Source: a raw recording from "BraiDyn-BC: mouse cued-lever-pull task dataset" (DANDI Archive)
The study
25 water-restricted, head-fixed mice were trained over 15 sessions to pull a lever with the right forelimb after a tone for water. Cortex-wide calcium activity was imaged during the task, at rest, and under anaesthesia with sensory stimuli, to relate it to movement and to learning.

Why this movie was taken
It is one of many resting-state recordings, made after training day 15, with the satiated mouse awake, no tones or rewards, and the lever free. Female VG1-GC#52 (VGluT1-Cre::Ai162, 129 days old) expresses GCaMP6s in excitatory neurons; the signal is population activity through intact skull, not single cells. Left panel: blue-excited fluorescence, fixed contrast. Right panel: blue minus violet dF/F, brighter = more active, from -4.0% to +31.9% against each pixel's 25th percentile in this clip; some blood-flow signal may remain on vessels. Olfactory bulbs at top, visual cortex at bottom, left hemisphere on left. The clip is a 59.4 s excerpt, 199 frames, each averaging 9 raw frames (about 0.3 s), so faster events are blurred. No scale. Lever pulled 7.5-10.2, 10.9-15.2, 21.2-23.3 and 23.7-29.1 s; no licks. The load sensor read high body movement at about 6-12 and 20-30 s, and low after 30 s.

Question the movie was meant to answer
How does activity across the dorsal cortex vary over time and between regions in an awake, uncued mouse, and does it relate to lever pulls and body movement?

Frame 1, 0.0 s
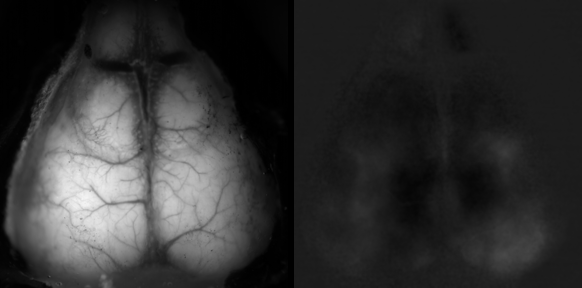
The dorsal cortex of an awake mouse is seen here through intact skull, from the olfactory bulbs back past frontal motor areas and parietal somatosensory cortex to visual cortex, with retrosplenial cortex along the midline. Excitatory neurons carry GCaMP6s, which brightens as calcium enters during spiking. Each region's signal therefore sums many cells and their neuropil, weighted toward superficial layers, and lags and smooths the spiking. In other work, callosal, thalamic and neuromodulatory inputs coordinate such activity, often symmetrically across hemispheres, and movement and arousal raise it widely. With no tones or rewards, this recording asks how much of the variation is internal and how much accompanies self-initiated pulls and body movement.

The cortex starts in a quiet state, before any lever pull: most of it lies near its own low baseline. Medial parietal cortex is below baseline in both hemispheres, in matching patches that suggest a shared lull in excitatory drive. The right posterolateral, probably visual, cortex and a right lateral patch, probably somatosensory, are mildly active, more so than their left counterparts, so symmetry is incomplete. The fluorescence panel's brightness differences mostly reflect expression, illumination and absorbing vessels, so they do not rank regions by activity.

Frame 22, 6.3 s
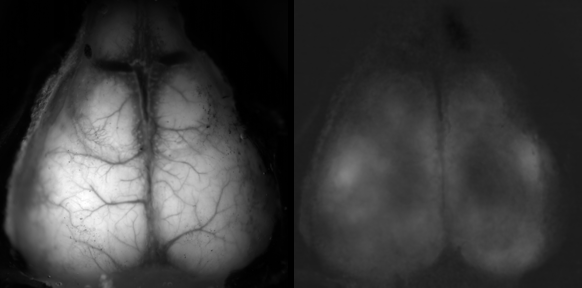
The cortex moves from internally varying rest into a widespread rise as body movement begins. While the mouse is still fairly still, lateral, probably somatosensory, and posterior cortex rise together in both hemispheres at 0.9-1.2 s. By 2-3 s frontal and then parietal areas fall below baseline on both sides. This points to shared swings in excitatory drive, perhaps callosal or thalamic, although residual blood-flow signal could deepen the dips. Regions also vary separately: the right visual area outlasts the first rise, and activity returns along the midline and posteriorly from 3.6 s.

Paired anterolateral frontal bands, probably orofacial motor cortex, appear by 5.1 s, and lateral face somatosensory cortex joins them at 5.7-6.0 s, reaching about 10% on both sides while limb cortex stays near baseline. By 6.3 s nearly all the dorsal cortex is raised. The load averaged over 4-6 s was no higher than at rest, so this frontolateral activity comes at or just before the onset of body movement and well before the 7.5 s pull. Face movement, arousal or preparation could each drive it; in other work cortex-wide activity changes seconds before self-initiated pulls (PMC9671502).

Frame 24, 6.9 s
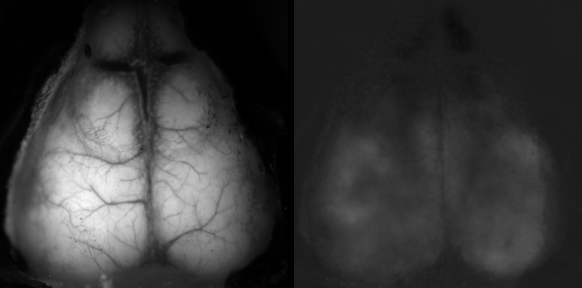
The widespread rise proves brief: frontal and left lateral excitatory drive falls back before the lever is pulled. Anterolateral frontal cortex drops from about 6% at 6.0 s to under 2% on both sides. The left lateral, probably face, peak falls from about 9% to 5% in the last 0.3 s and breaks into weaker anterior and posterior foci around a dimmer centre. A drop this fast suggests that spiking there fell sharply, leaving GCaMP6s to release its calcium, though residual blood-flow signal could exaggerate it.

The decline is regional. Visual cortex holds its level, right lateral cortex behind the face area rises slightly, and the right parietal patch stays at about 3%, so it no longer stands out only because its surroundings have fallen. The left medial strip beside the midline, possibly secondary motor or cingulate cortex, fades but remains raised. Uniform withdrawal of arousal would not readily explain this; changing sensory feedback and local recurrent activity probably contribute. Frontal cortex shows no build-up toward the 7.5 s pull so far.

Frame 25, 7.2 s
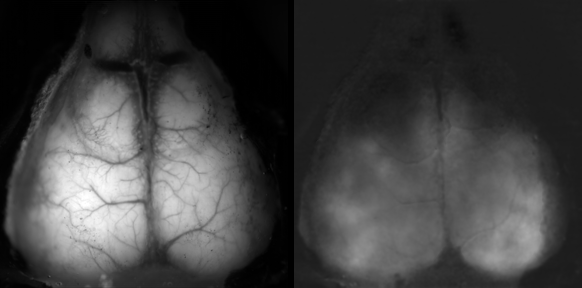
A second, larger surge of excitatory activity now sweeps the posterior cortex, so the fall at 6.9 s was a trough between surges rather than the end of the response. Within one 0.3 s frame, visual, retrosplenial, parietal and lateral somatosensory cortex rise together in both hemispheres. Right posterolateral visual cortex rises most, by about 12%, continuing its earlier bias. Such near-simultaneous recruitment suggests shared thalamic, callosal or arousal-related drive. Movement may also have changed visual or whisker input, but the frames cannot separate these.

Anterolateral frontal cortex does not join, staying within about 1% of baseline on both sides, while medial frontal strips beside the midline rise. The boundary is fairly sharp, so the drive is regional rather than a global gain. The pull is only 0.3 s away, and lateral frontal cortex still shows no build-up. Vessel outlines have appeared, suggesting slight brain motion or residual blood-flow signal, but these thin lines are unlikely to explain the broad rise.

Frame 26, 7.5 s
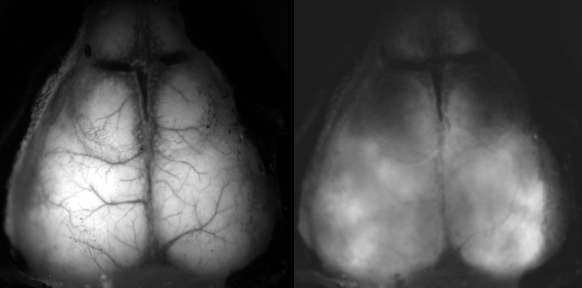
Excitatory drive keeps building across the posterior cortex as the lever pull begins, and the surge now separates into regional peaks. Lateral somatosensory cortex rises strongly on both sides, with the right nearly matching the visual area behind it. More medial patches, probably limb or trunk somatosensory cortex, brighten in both hemispheres to about 19%. Retrosplenial cortex beside the posterior midline rises less, to about 12%, so it now stands out as relatively quiet. This pattern fits body-wide sensory feedback on top of shared thalamic or arousal-related drive.

The medial patches are not confined to the left hemisphere, opposite the pulling right forelimb. As the surge also began before the pull, general body movement explains it better than the pull alone, although preparation could contribute.

Medial frontal cortex strengthens, while anterolateral frontal cortex rises only to about 3% and remains low. The olfactory bulbs also rise, perhaps with sniffing, though brain motion or residual blood-flow signal could contribute there.

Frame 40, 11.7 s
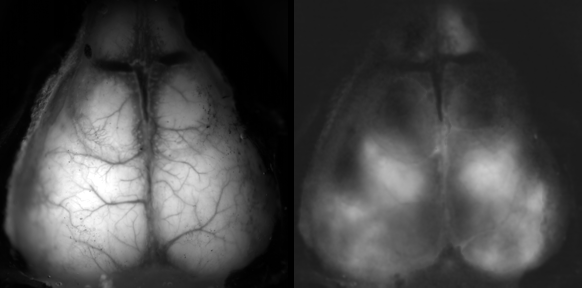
The surge resolves into sustained somatosensory activity: paired medial patches, probably limb and trunk cortex, reach about 30% by 8.1 s, roughly 0.6 s into the pull. Parts of both exceed the display range for a time, so their exact peak is hidden; the left declines from about 9.3 s and the right from 9.9 s. They are still above 20% at 11.7 s, longer than GCaMP6s decay alone would readily explain, so excitatory neurons there probably keep firing, driven by limb and postural feedback while the body moves. The right patch is at least as strong as the left, again arguing against a response to the right forelimb alone.

Elsewhere drive withdraws. Retrosplenial and medial visual cortex dim by 9.0 s, medial frontal cortex fades, and left lateral cortex in front of the probable whisker area falls to about baseline, while its right counterpart falls more slowly. Inhibition or lost input could contribute, as could residual blood-flow signal.

The left patch's anterolateral part, possibly forelimb cortex, halves during the first pull while the right stays high. It recovers to about 19% by 11.1 s, but the recovery begins at 10.5 s, between the pulls, so it does not show feedback from the second pull. Only the right olfactory bulb stays raised, making the earlier sniffing suggestion less convincing.

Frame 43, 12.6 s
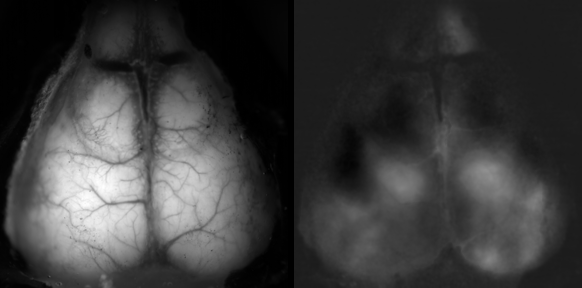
Excitatory drive withdraws across the cortex as body movement subsides at about 12 s, even though the lever stays pulled until 15.2 s. The paired medial somatosensory patches sag slowly to about 20% at 12.0 s, then fall together to about 13% over 0.6 s, and lateral and posterior cortex dim as well. Holding the lever is therefore not enough to sustain this activity. Loss of limb and postural feedback, along with falling arousal, probably lets firing drop, and slow GCaMP6s decay would account for some of the remaining signal.

The left patch's anterolateral extension, possibly forelimb cortex, has largely gone by 12.6 s and the right one fades alongside it, so neither follows the lever being held.

Left lateral cortex and parts of frontal cortex on both sides sink slightly below baseline, most deeply in left lateral cortex. Before blood-flow correction, fluorescence there is still a few per cent above its own baseline, so this dip arises from the correction and is weak evidence for silenced neurons. The right visual focus fades less, keeping its earlier bias.

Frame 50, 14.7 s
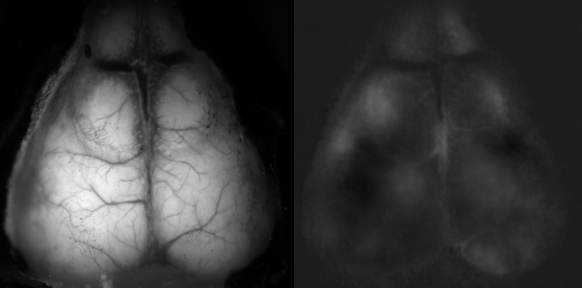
Excitatory activity shifts from posterior to frontal cortex while the lever is still held and the body is fairly still. The paired medial somatosensory patches keep fading until about 14.4 s, with a time constant of about 1.3 s, and leave only faint remnants. This tail fits dwindling limb feedback plus slow GCaMP6s decay. Visual and posterolateral cortex settle too, the right visual focus last.

Lateral, probably somatosensory, cortex reads below baseline on both sides, most widely at 13.8 s, then partly recovers. Before blood-flow correction, fluorescence there only returns to about its own baseline, so most of this dip probably reflects blood-volume changes after the movement rather than a real pause in firing.

Anterolateral frontal cortex instead recovers by 13.2 s, pauses, then brightens on both sides at 14.4-14.7 s, more strongly on the left, where a lateral strip joins it. These probably motor and orofacial areas may be driving small face or jaw movements, though no licks were detected. Preparation for release at 15.2 s is also possible, but the bilateral pattern is not specific to the right forelimb.

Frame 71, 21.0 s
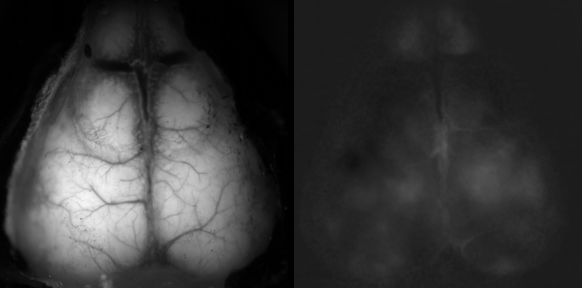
A brief cortex-wide rise in excitatory drive follows the lever's release at 15.2 s, then gives way to two separate networks. By 15.6 s nearly all of the dorsal cortex is raised, although the load sensor reads little body movement, so release feedback, small face or limb movements, or arousal may be responsible; residual blood-flow signal could add to so even a rise. By 16.8 s parietal and lateral somatosensory cortex has fallen back, while the anterolateral frontal bands and paired visual patches stay active. The frontal activity outlasts the release, so preparation for it cannot fully explain those bands.

The frontal bands fade by 18.0 s, the visual patches more slowly, leaving a quiet cortex at 19.8 s. As body movement resumes, medial somatosensory patches rise again by 21.0 s, just before the next pull. The right is stronger, opposite to the bias expected for right forelimb preparation, so postural or left-limb feedback is more likely. Left lateral cortex keeps a small focus below baseline.

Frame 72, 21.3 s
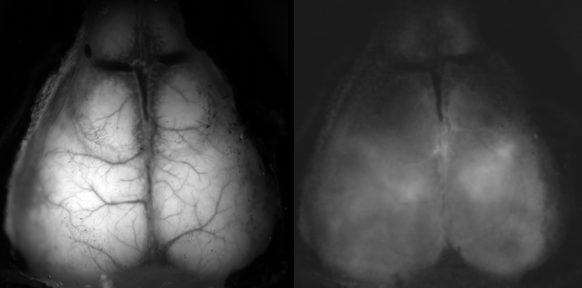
A second posterior surge of excitatory activity begins as the lever pull starts at about 21.2 s, repeating the main layout of the 7.2-7.5 s surge. Within one 0.3 s frame, parietal, lateral somatosensory, visual and, less strongly, retrosplenial cortex rise in both hemispheres, and the left lateral focus that was below baseline fills in. Anterolateral frontal cortex again stays low, so the split between frontal and posterior cortex recurs with movement. Shared thalamic or arousal-related drive probably recruits the posterior areas together.

The order differs this time: the medial somatosensory patches were already active at 21.0 s and remain the peaks, whereas right visual cortex led the earlier surge. Limb or postural feedback may therefore have started first. A new right anterolateral focus, possibly forelimb cortex, lies on the same side as the pulling limb, so left forelimb bracing or general movement explains it better than the pull. Sharpened vessel edges suggest slight brain motion, which cannot readily produce these broad rises.

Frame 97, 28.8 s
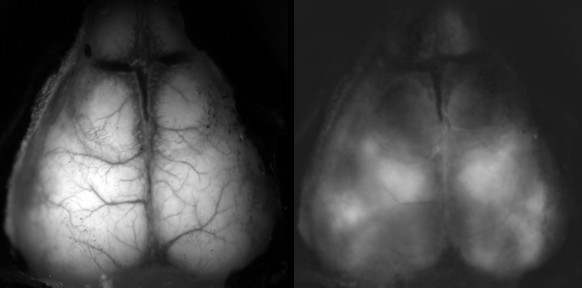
Excitatory activity passes from the broad posterior surge into sustained limb and trunk somatosensory activity, as in the first movement bout. By 22.5 s the paired medial patches brighten strongly and extend anterolaterally into probable forelimb cortex on both sides. The right extension keeps a modest lead through 28.8 s, on the side of the pulling limb, so left-limb bracing or posture explains it better than the pull. The patches stay above about 18% to 28.8 s, through the brief release and second pull at 23.3-23.7 s. GCaMP6s decay cannot explain a plateau this long; continuing limb and postural feedback probably keeps these neurons firing while the body moves.

Retrosplenial and medial visual cortex dim by 23.7 s, and left lateral cortex falls around a persistent posterior focus, possibly whisker cortex. Left posterolateral cortex rises briefly, from about 5 to 10%, at 23.4-23.7 s, around the release; sound or touch from the lever is a possible cause. Frontal cortex stays low. Local inhibition or reduced input could sharpen this map, with residual blood-flow signal contributing.

By 28.8 s the anterolateral extensions weaken on both sides, although the lever is still held, so forelimb feedback may be declining. Posterolateral and visual cortex partly recover in both hemispheres.

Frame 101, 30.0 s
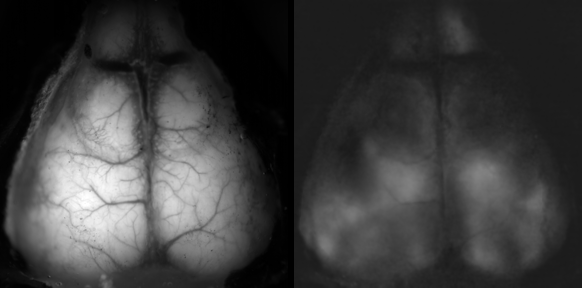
Limb and trunk somatosensory activity starts to switch off as the lever is released at 29.1 s and the movement bout ends near 30 s. The paired medial patches fade together from 29.4 s, as after the first bout, but remain raised at 30.0 s. Dwindling limb and postural feedback probably lowers firing, with slow GCaMP6s decay stretching the tail. Release and the end of movement nearly coincide, so this decline cannot separate them.

The right anterolateral extension fades first, while a small left focus, possibly forelimb cortex, stays distinct through 29.4 s. The earlier left-biased weakening was therefore not a lasting trend; brief right forelimb release feedback is possible, but the evidence is weak.

Left lateral cortex sinks to or below baseline. Behind it, the probable whisker focus gives way by 30.0 s to one at the posterolateral edge, perhaps auditory or lateral visual cortex. Right visual cortex also persists, so posterior sensory drive does not simply follow the somatosensory decline.

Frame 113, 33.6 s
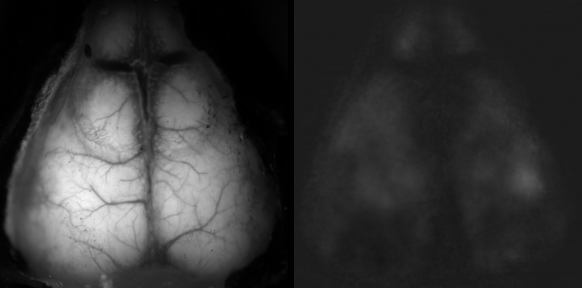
Excitatory drive withdraws as the mouse becomes still, while two local events stand out. The paired limb and trunk somatosensory patches fall together to a low level by about 31.8 s, halving roughly every 0.7-0.9 s. An indicator with GCaMP6s-like kinetics halves in about 0.6 s in visual cortex (PMC4846379), so firing may have stopped quickly or tapered with limb and postural feedback; the decline cannot say which. The left posterolateral focus, perhaps auditory or lateral visual cortex, goes on strengthening to about 12% at 30.3 s and outlasts the left patch, remaining distinct to about 31.8 s. It has no equal on the right, so it is a local response rather than part of the general decline. Right visual cortex also fades.

Lateral, probably somatosensory, cortex drops below baseline on both sides, deepest on the left near 31.2-31.5 s, and recovers by 33.0 s. A similar dip followed the first bout. Both appear only after blood-flow correction: uncorrected fluorescence stays slightly above its baseline here, so blood-volume recovery after movement explains the dip better than inhibition.

Right lateral, probably whisker, cortex then brightens from 33.0 to 33.6 s, with weaker rises in anterolateral cortex on both sides. With the body still and the lever free, left whisker movement or spontaneous activity could explain this; pull-related feedback could not readily do so.

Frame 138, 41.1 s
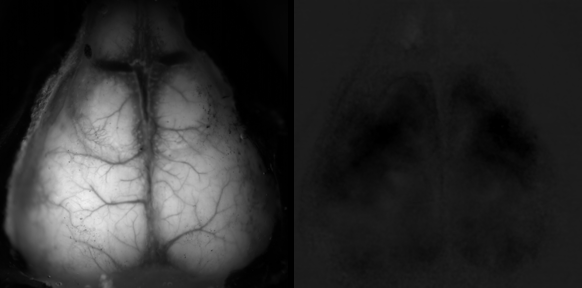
Excitatory activity builds into a strong frontal and lateral event while the body is still and the lever free. The right lateral focus fades as both hemispheres rise at 34.8 s. By 36.0 s probable orofacial motor and face somatosensory cortex form paired bright bands, strongest on the left, where they exceed 20%, while visual and retrosplenial areas stay near baseline and limb cortex only weakly raised. Unmonitored jaw or whisker movement, with its sensory feedback, could explain this; internally generated activity is also possible. Neither pull nor whole-body movement is therefore needed for strong cortical activity.

The bands do not simply decay: they fall, then fire again on both sides at 37.5 s and more weakly at 39.3 s, each time within 0.3 s. Repeated bursts, from repeated face movements or recurrent frontal activity, therefore prolong the event beyond GCaMP6s decay. Between bursts the bands shrink from behind: face cortex has largely gone by 39.9 s and the frontal foci by 41.1 s.

A bilateral dip below baseline appears along their medial edge by 38.7 s and spreads over limb and lateral parietal cortex by 40.2 s, then forward as the bands retreat. Uncorrected fluorescence falls there by about 3% as well, so blood-flow correction did not create it. Inhibition or lost input is plausible, and body movement is not needed.

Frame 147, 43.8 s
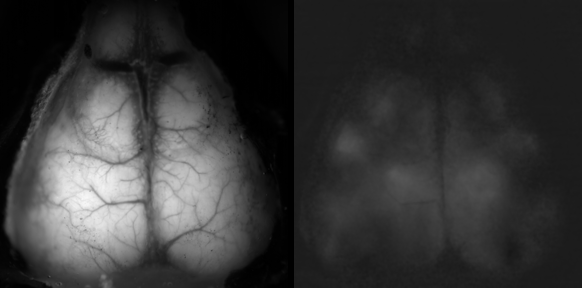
The frontolateral network stays suppressed, then fires again abruptly, and activity passes on to posterior cortex. The bilateral dip is broad and deep at 41.4 s and shrinks anterolaterally by 42.9 s. Meanwhile left lateral, probably whisker, cortex activates alone by 42.0 s, joined by a more medial, possibly limb, focus. One-sided input such as right whisker contact, or spontaneous activity, could explain this.

At 43.2 s probable orofacial motor and face somatosensory cortex rise out of the dip on both sides within 0.3 s, again strongest on the left, where the peak lies in front of the whisker focus. Neurons there were therefore still excitable, and the rise is too fast for blood flow alone. Skull edges sharpen in the same frame, hinting at slight movement, although body load stays low.

By 43.8 s the frontal bands have largely faded, unlike the slow decline after 36 s, while paired parietal and more posterior areas rise. Feedback from a small movement, or an arousal-related drive, could recruit them.

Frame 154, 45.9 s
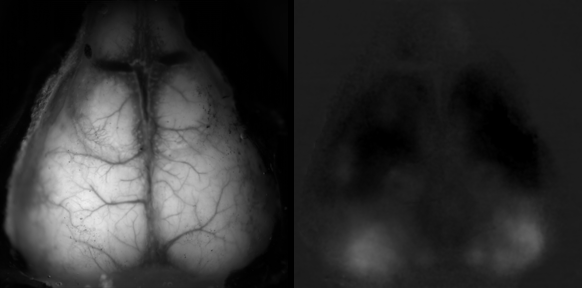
Excitatory drive sweeps posterior cortex and then narrows to the visual areas, again while anterolateral frontal cortex falls. By 44.1 s parietal, lateral somatosensory, visual and retrosplenial cortex have risen on both sides, peaking near 44.4 s at about half the size of the surge during the first pull. It resembles the surges at 7.2 and 21.3 s, but the lever is free and the load rises only slightly, from 0.2 to 0.5 over 44-46 s, so neither pulling nor large movement is required. Arousal or a small movement could supply the shared thalamic drive.

The limb and trunk patches, stronger on the left, largely fade by 45.9 s instead of forming a plateau. Their brevity supports the idea that continuing feedback sustained them during movement. Paired visual foci peak at about 45.0 s and outlast them, perhaps through eye movement, visual input or local recurrence.

The frontal dip deepens by 45.0 s and spreads back into lateral somatosensory cortex; by 45.9 s the left front partly recovers while the right stays low. Uncorrected fluorescence falls there by a similar 3%, so inhibition or reduced input is more plausible than an effect of blood-flow correction. Orofacial cortex can be actively suppressed in other tasks, where electrodes confirmed it (PMC8285666).

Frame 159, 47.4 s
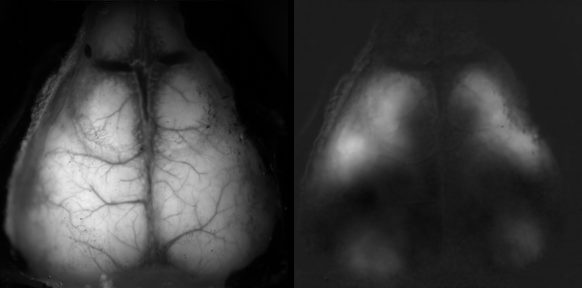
The frontolateral network fires again, a third strong event after those near 36 and 43.2 s, while the visual areas settle. Frontal cortex first climbs back toward baseline on both sides through 46.5 s, and the dip retreats backward, so suppression probably lifts before firing resumes. Probable orofacial motor and face somatosensory cortex then brighten together from 46.8 s and keep strengthening to 47.4 s, again peaking in left face cortex. This build-up is slower than the 0.3 s burst at 43.2 s, suggesting drive that accumulates through input or recurrent excitation.

Probable whisker cortex behind the left peak stays below baseline, and limb and medial frontal areas remain low, so jaw or face movement fits better than whisking or general arousal. Slightly sharpened skull edges hint at movement, though body load is low and no licks occurred; internally generated activity remains possible. The visual foci fade steadily across the whole interval, already well before the frontal bands rise, so the frontal event does not switch them off.

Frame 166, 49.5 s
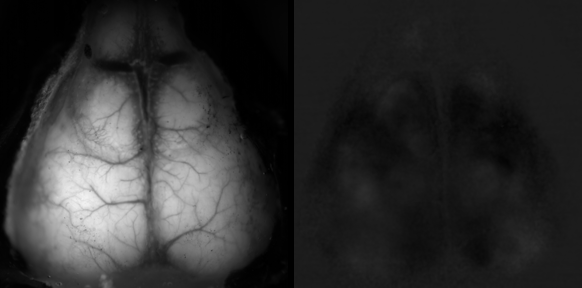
The frontolateral network pulses again and then shuts down, and suppression once more follows its firing. Probable orofacial motor and face somatosensory cortex stay strong to 47.7 s, drop by about half at 48.0 s, and rebound on both sides within 0.3 s at 48.3 s. Repeated pulses suggest repeated small face movements or a rhythmic internal drive. At 48.6 s the bands are already weakening as parietal and midline posterior cortex rise modestly and the dip over left whisker cortex fills in. This suggests a brief drive shared more widely, perhaps arousal or a small movement, though body load stays low.

The bands then collapse on both sides between 48.6 and 49.2 s, with left face cortex outlasting the frontal part. So steep a fall probably needs spiking to stop abruptly; GCaMP6s decays slowly, so residual blood inflow may steepen it. By 49.5 s frontal and anterolateral cortex lies slightly below baseline, more on the right, so this dip now follows all three strong frontolateral events. It is present before blood-flow correction too, which favours inhibition or reduced input.

Weak paired medial parietal patches and a left lateral, possibly whisker, focus remain, while the visual foci have nearly gone.

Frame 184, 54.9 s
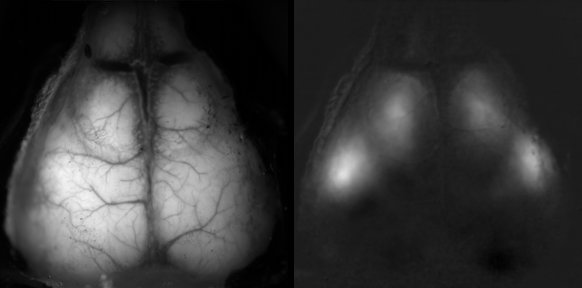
The frontolateral network recovers from suppression and fires a fourth strong event, again with the body still and the lever free. Anterolateral frontal cortex stays mostly below baseline on both sides through 52.8 s, with the right recovering last, and is close to baseline by 54.0 s. Inhibition lifting or returning input could explain this.

Meanwhile weak activity moves between areas: parietal and lateral bands at 50.4 s, medial limb or trunk patches at 51.3 s, then probable whisker cortex on both sides at 51.9 s, stronger on the left, with a small medial frontal focus. Brief whisking could coactivate sensory and motor areas, but spontaneous activity is equally possible. At 53.4 s retrosplenial, parietal and visual cortex rise together by a few per cent while frontal cortex is still low, a faint version of the earlier posterior surges without any pull or clear movement.

Probable orofacial motor and face somatosensory cortex then rise together, mostly within the single 0.3 s frame ending the quiet at 54.6 s, and peak in face cortex on both sides by 54.9 s. Limb and retrosplenial areas stay low, and a right visual spot dips. This recurring map suggests a stable circuit, driven by unmonitored face or jaw movement or internally; skull edges sharpen at 54.6 s, hinting at slight motion.

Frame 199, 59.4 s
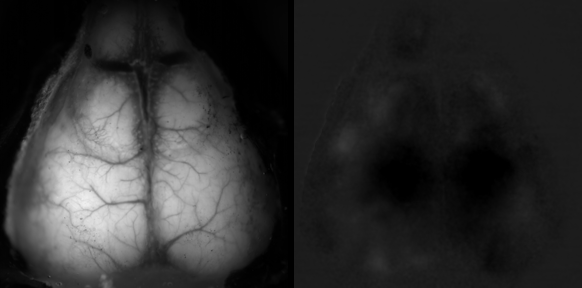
The fourth frontolateral event continues in pulses and then winds down, and limb and trunk cortex falls below baseline as it ends. Probable orofacial motor and face somatosensory cortex fluctuate to 56.4 s, then fire again at 56.7 s, when the frontal bands are stronger than at 54.9 s and left face cortex is back near 20%. Frontal cortex stays strong through 57.6 s as face cortex declines, especially on the right. At 57.0 s parietal and midline cortex rise slightly, as in the weak shared drive at 48.6 s. By 57.9 s medial frontal and parietal cortex drop below baseline on both sides, confining activity to anterolateral rims that last to 58.8 s and nearly vanish by 59.4 s.

Paired medial parietal dips are then deepest, resembling the lull at 0 s. Similar dips lay medial to the bands as the first event faded near 40 s. These areas were barely active in this event and their uncorrected fluorescence falls too, so inflow after local firing explains them poorly; withdrawn thalamic drive or inhibition fits better. The clip ends just as frontolateral cortex returns to baseline, so whether suppression follows there this time cannot be told.

Overall, movement bouts accompany sustained limb and trunk activity, but strong frontolateral events need neither pulls nor high body movement.

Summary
Excitatory neurons across the dorsal cortex switch between a few recurring, largely bilateral patterns, probably shaped by thalamic, callosal and arousal-related drive.

From a quiet start, frontal and face cortex rose at 5.7-6.0 s and nearly all the cortex by 6.3 s, as body movement began. A posterior surge followed at 7.2-7.5 s and recurred at 21.3 s, each time with anterolateral frontal cortex low. Both surges resolved into paired medial, probably limb and trunk, somatosensory patches that stayed active through the movement bouts (11.7 and 28.8 s) and faded afterwards. GCaMP6s decay is too short to explain these plateaus, so sensory feedback probably sustained firing.

After 30 s, with the body still, probable orofacial motor and face somatosensory cortex fired strongly in pulses near 36, 43.2, 47.4 and 54.9 s. Activity passed to posterior cortex at 43.8-45.9 s. Frontolateral cortex dipped below baseline after the first three events; medial parietal cortex dipped as the fourth ended (59.4 s), when the clip stops.

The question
The movie answers partly. Activity varies clearly by time and region: compare the lull at 0 s, medial somatosensory plateaus at 11.7 and 28.8 s, the frontolateral bands at 36 s and medial dips at 59.4 s. Sustained limb and trunk activity accompanied both movement bouts (correlation with load about 0.9 over 2 s bins), whereas frontolateral activity was almost unrelated to load or pulls in its frontal part. Body movement explains the limb plateaus better than pulling: cortex rose before the 7.5 s pull, both hemispheres responded, and the patches faded from about 12 s while the lever stayed held to 15.2 s. Strong activity without pulls or high body load shows that neither is required. Pulls and load overlap too much (correlation 0.84) in two bouts to isolate pull effects or causes, and face movement was not reported.

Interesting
1. The frontolateral map recurred four times in a still body and also appeared at 5.7-6.0 s, as the first bout began. Similar bilateral bands occur at rest in two other mice, and in this mouse's task session a similar map appeared at the start of two rewarded licking bouts, but also once without licks. Face or jaw movement, or a stable internal circuit, could produce it. The recurrence is clear and the cause uncertain; the stronger left side may partly reflect dimmer tissue at the right edge. Face video and electromyography, then local anaesthesia of the face, would separate these.

2. Dips below baseline differ in kind. Those beside the limb patches after movement (12-14 and 31 s) appear only after blood-flow correction, so they probably reflect blood volume. Those around frontolateral events after 38 s are also present, at about 2-3%, before correction, so inhibition or lost thalamic input is plausible. I am confident of this difference, not of suppressed spiking. Electrode recordings with interneuron imaging and separate haemodynamic measurement would test it.

3. Posterior surges coincided with low anterolateral frontal activity, at 7.2 and 21.3 s with movement and at 44.1-45.0 s with only a slight load rise. This could be a shared switch between networks, but over the whole clip frontal and posterior signals are only weakly opposed (correlation -0.17), so confidence is low to moderate. Correlations across many recordings with pupil tracking, then thalamic silencing, would test it.

